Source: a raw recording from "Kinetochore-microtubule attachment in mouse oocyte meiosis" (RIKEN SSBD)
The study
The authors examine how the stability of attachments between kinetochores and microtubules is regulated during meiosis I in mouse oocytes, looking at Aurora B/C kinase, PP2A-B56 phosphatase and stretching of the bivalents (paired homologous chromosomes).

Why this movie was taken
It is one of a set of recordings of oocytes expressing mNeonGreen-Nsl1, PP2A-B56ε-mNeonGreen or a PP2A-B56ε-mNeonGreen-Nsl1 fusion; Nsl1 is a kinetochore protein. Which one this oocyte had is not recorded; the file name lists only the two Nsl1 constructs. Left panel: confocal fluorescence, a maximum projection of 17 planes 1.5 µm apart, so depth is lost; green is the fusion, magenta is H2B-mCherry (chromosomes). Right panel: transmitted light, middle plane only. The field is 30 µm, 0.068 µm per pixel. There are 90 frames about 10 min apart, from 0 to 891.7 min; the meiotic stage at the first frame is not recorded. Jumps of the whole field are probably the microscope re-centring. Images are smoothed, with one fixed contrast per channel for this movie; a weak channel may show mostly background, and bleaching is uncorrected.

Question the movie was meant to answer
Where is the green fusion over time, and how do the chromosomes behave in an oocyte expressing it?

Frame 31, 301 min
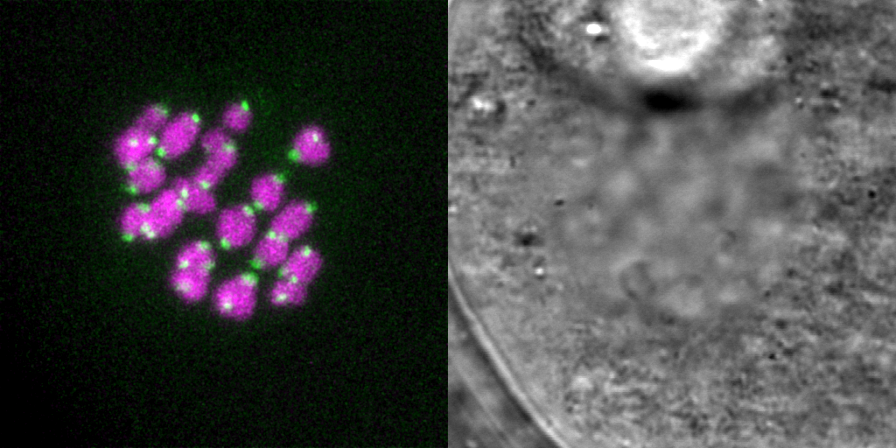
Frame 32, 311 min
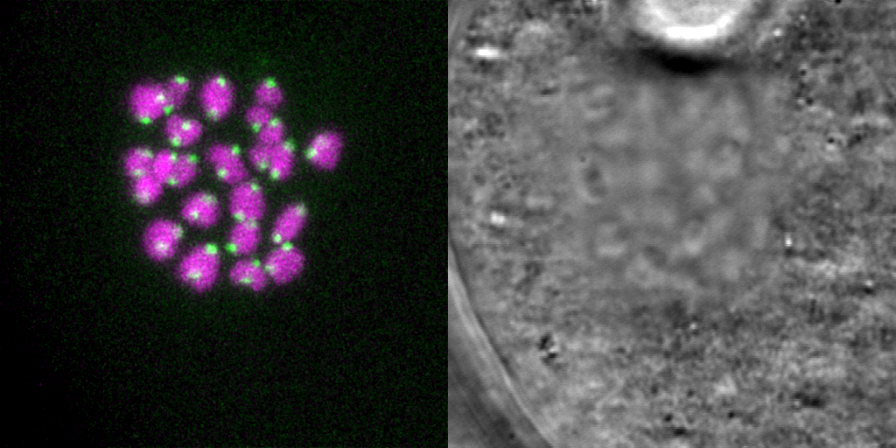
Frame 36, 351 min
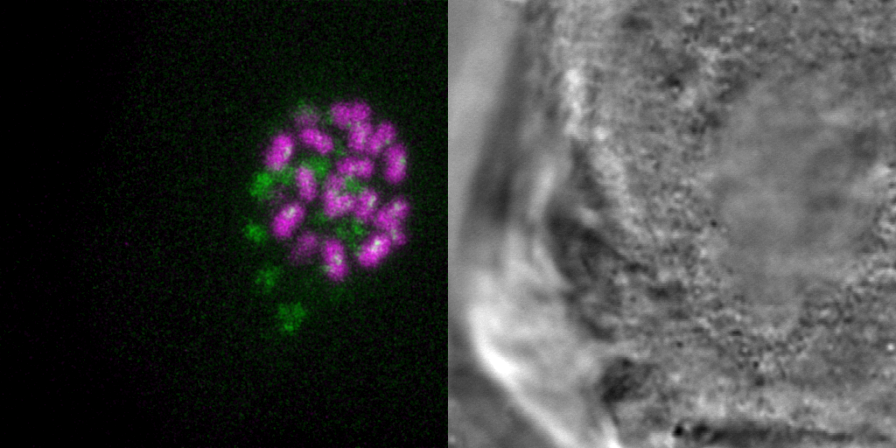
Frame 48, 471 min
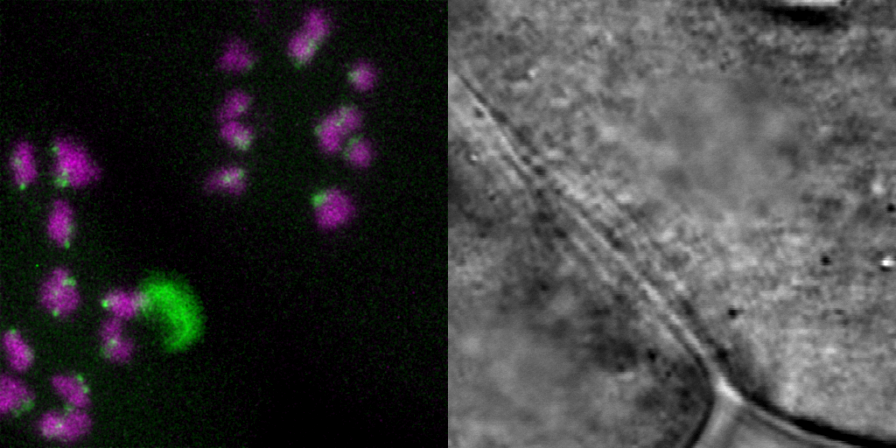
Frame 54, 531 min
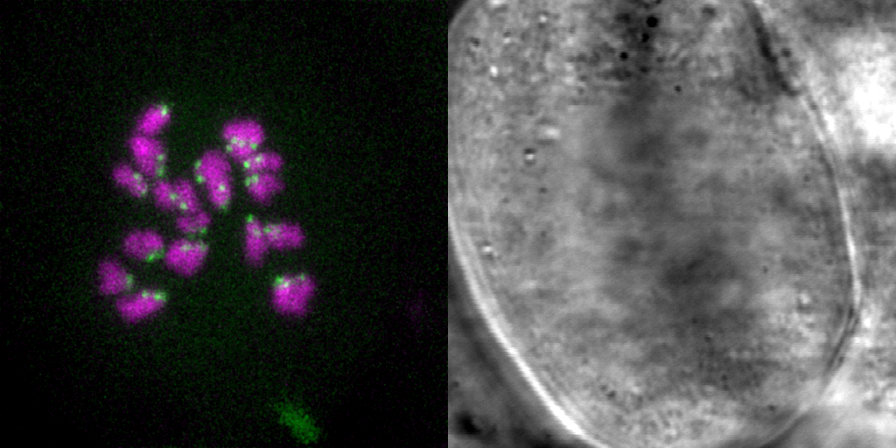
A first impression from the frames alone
The fusion leaves kinetochores at anaphase I and reloads without a nucleus forming between divisions. Seen (measured in earlier notes): puncta fall to about half by 351 min and to less than a fifth by 391–401 min while H2B-mCherry stays bright, then return by 471 min. Inference: the anchoring follows the cell cycle, perhaps through kinase activity, instead of being fixed. If this is the tethered phosphatase, the tether is lost in the window between divisions, so effects on meiosis II attachments would begin with reloading. Tight packing of chromosomes could obscure puncta, but not easily remove their total signal.

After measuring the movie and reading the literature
Green kinetochore tag fades, returns between egg divisions
In four of four filmed mouse eggs, green spots at the chromosomes' microtubule-attachment sites faded sharply around the end of the first division, and in three of the four they clearly brightened again; the cause was not tested.

Untested first: no raw stacks, inner-kinetochore reference, envelope marker, kinase readout or construct identity was available. The cause is therefore inference.

Kinetochores are the protein pads by which chromosomes hold microtubules. A green fusion, probably containing the Mis12-complex protein Nsl1, marks them in meiosis I. In four of four movies its puncta fade around the end of that division; in three of four their raw brightness clearly returns.

In the main movie the amplitude of the 20 brightest puncta falls from 0.60 at 331 min to 0.063 at 401 min, then reaches 0.129 at 431 min. During that twofold rise the set's integrated H2B is flat (3503, 3309), so neither bleaching nor a return from depth explains it. The ten brightest on the set inferred to be the oocyte's reach 0.242 by 461 min.

Several measurements narrow the claim. The spindle is seen end-on, so one chromosome set leaves the volume at anaphase. H2B then dims further, showing that depth contributes. Corrected by H2B, about 30% of the green remains, mostly diffuse. Choosing the 20 brightest from two sets before anaphase and one afterwards exaggerates the fall. L1 recovers only weakly in raw brightness (0.084 to 0.11-0.14). In L9 and L1 the followed set is probably the polar body's. In L22, separated sets keep full puncta, so loss belongs to late anaphase and telophase.

Could the display have produced it? Maximum projection of planes 1.5 µm apart can miss puncta and lose them in clumped chromatin. Twenty artificial puncta at 20% of metaphase brightness would have been detected in the telophase frames. Allowing for depth, the residual limit is about 17-25%. Projection may enlarge the fall but is unlikely to create all of it.

The interpretation is partly supported. Cell-cycle control fits, and the nearest opened paper shows Dsn1, of the same complex, lost by telophase in human mitosis, with dephosphorylation needed for full release. Mouse spermatocytes lose outer kinetochore proteins by telophase I and reload them in interkinesis. Here no kinase was measured. The tethered-phosphatase claim cannot be tested because the construct is not recorded. No nucleus is visible between divisions, but no envelope was imaged.

The source paper was not retrievable. What is left as new is the time course of this fusion across the interval in four live mouse oocytes: a new case of a known kind, of modest interest. Raw stacks, CENP-C and a block to cyclin B loss would settle cause and extent.

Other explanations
1. Depth, projection or packing hides puncta. For: H2B integral falls about 40% beyond halving, cytoplasmic green falls, 1.5 µm planes can miss puncta, maximum projection raises background in clumped chromatin. Against: spike-in detects 20% puncta (33% if depth-dimmed); amplitude doubles at flat H2B. Sole cause 0.1; contributor 0.8.

2. Bleaching. Against: signal rises again. 0.01.

3. Half the kinetochores leaving the volume. For: integrated H2B halves at 341-361 min. Explains part of total loss and some selection bias, not a tenfold amplitude fall. Sole cause 0.01.

4. The fusion is B56ε following BubR1, so the loss is BubR1 leaving. For: this construct is in the set. Against: file name lists only Nsl1 constructs. 0.1.

5. Degradation and resynthesis. For: main cytoplasmic green falls 0.043 to 0.008 and rises later. Against: depth and display floor (54% zero pixels, frame 41) affect this; L22 cytoplasm does not track the loss. 0.1.

6. Redistribution to the bright green body near the cell boundary (frames 39-56). For: appears as puncta fade. Identity unknown, possibly debris or midbody; untested. 0.05.

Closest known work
Nearest opened: PMC8595645, HeLa mitosis. Dsn1 (same complex as Nsl1) and Nuf2 are lost by telophase; Dsn1 dephosphorylation is required for full release. Same complex and phase. Differs: mitosis, and kinases tested.

PMC2652116 (opened): mouse spermatocytes; BubR1, CENP-E and CPC proteins leave by telophase I and reload in interkinesis. Differs: male, fixed, other proteins, interkinesis nucleus.

PMC5957430 (opened): live fly spermatocytes; Spc105 absent in interkinesis. Mis12 in interkinesis is in a supplementary figure not seen.

PMC13336412 (opened in part): MIS12 at mouse oocyte kinetochores in both divisions; nothing on the interval in passages read.

PMC2765619 (opened in part): Bub3 and Bub1 at oocyte anaphase. PMC5342138 (opened in part): Spc24 at MI and MII, no stage between.

Left as new: only the time course of this fusion across the interval in four live mouse oocytes (in two, probably the polar body set).

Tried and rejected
- Whole-field integrated green: mixes one or two sets; replaced by punctum amplitude and split sets.
- A threefold rise at flat H2B, stated in my first draft: withdrawn, because it compared 20 with 10 brightest puncta; like-for-like it is twofold.
- H2B-normalised recovery in L1 as full support: withdrawn, because the denominator falls.
- Green-only patches at 351 min as shed kinetochore material: unsupported; could be motion between channels.
- L9 as a no-loss control: rejected; it also fades.
- Permuted noise floor: approximate, because it destroys spatial correlation.
- Five searches for oocyte KMN loss between divisions found no direct report; weak evidence of absence.

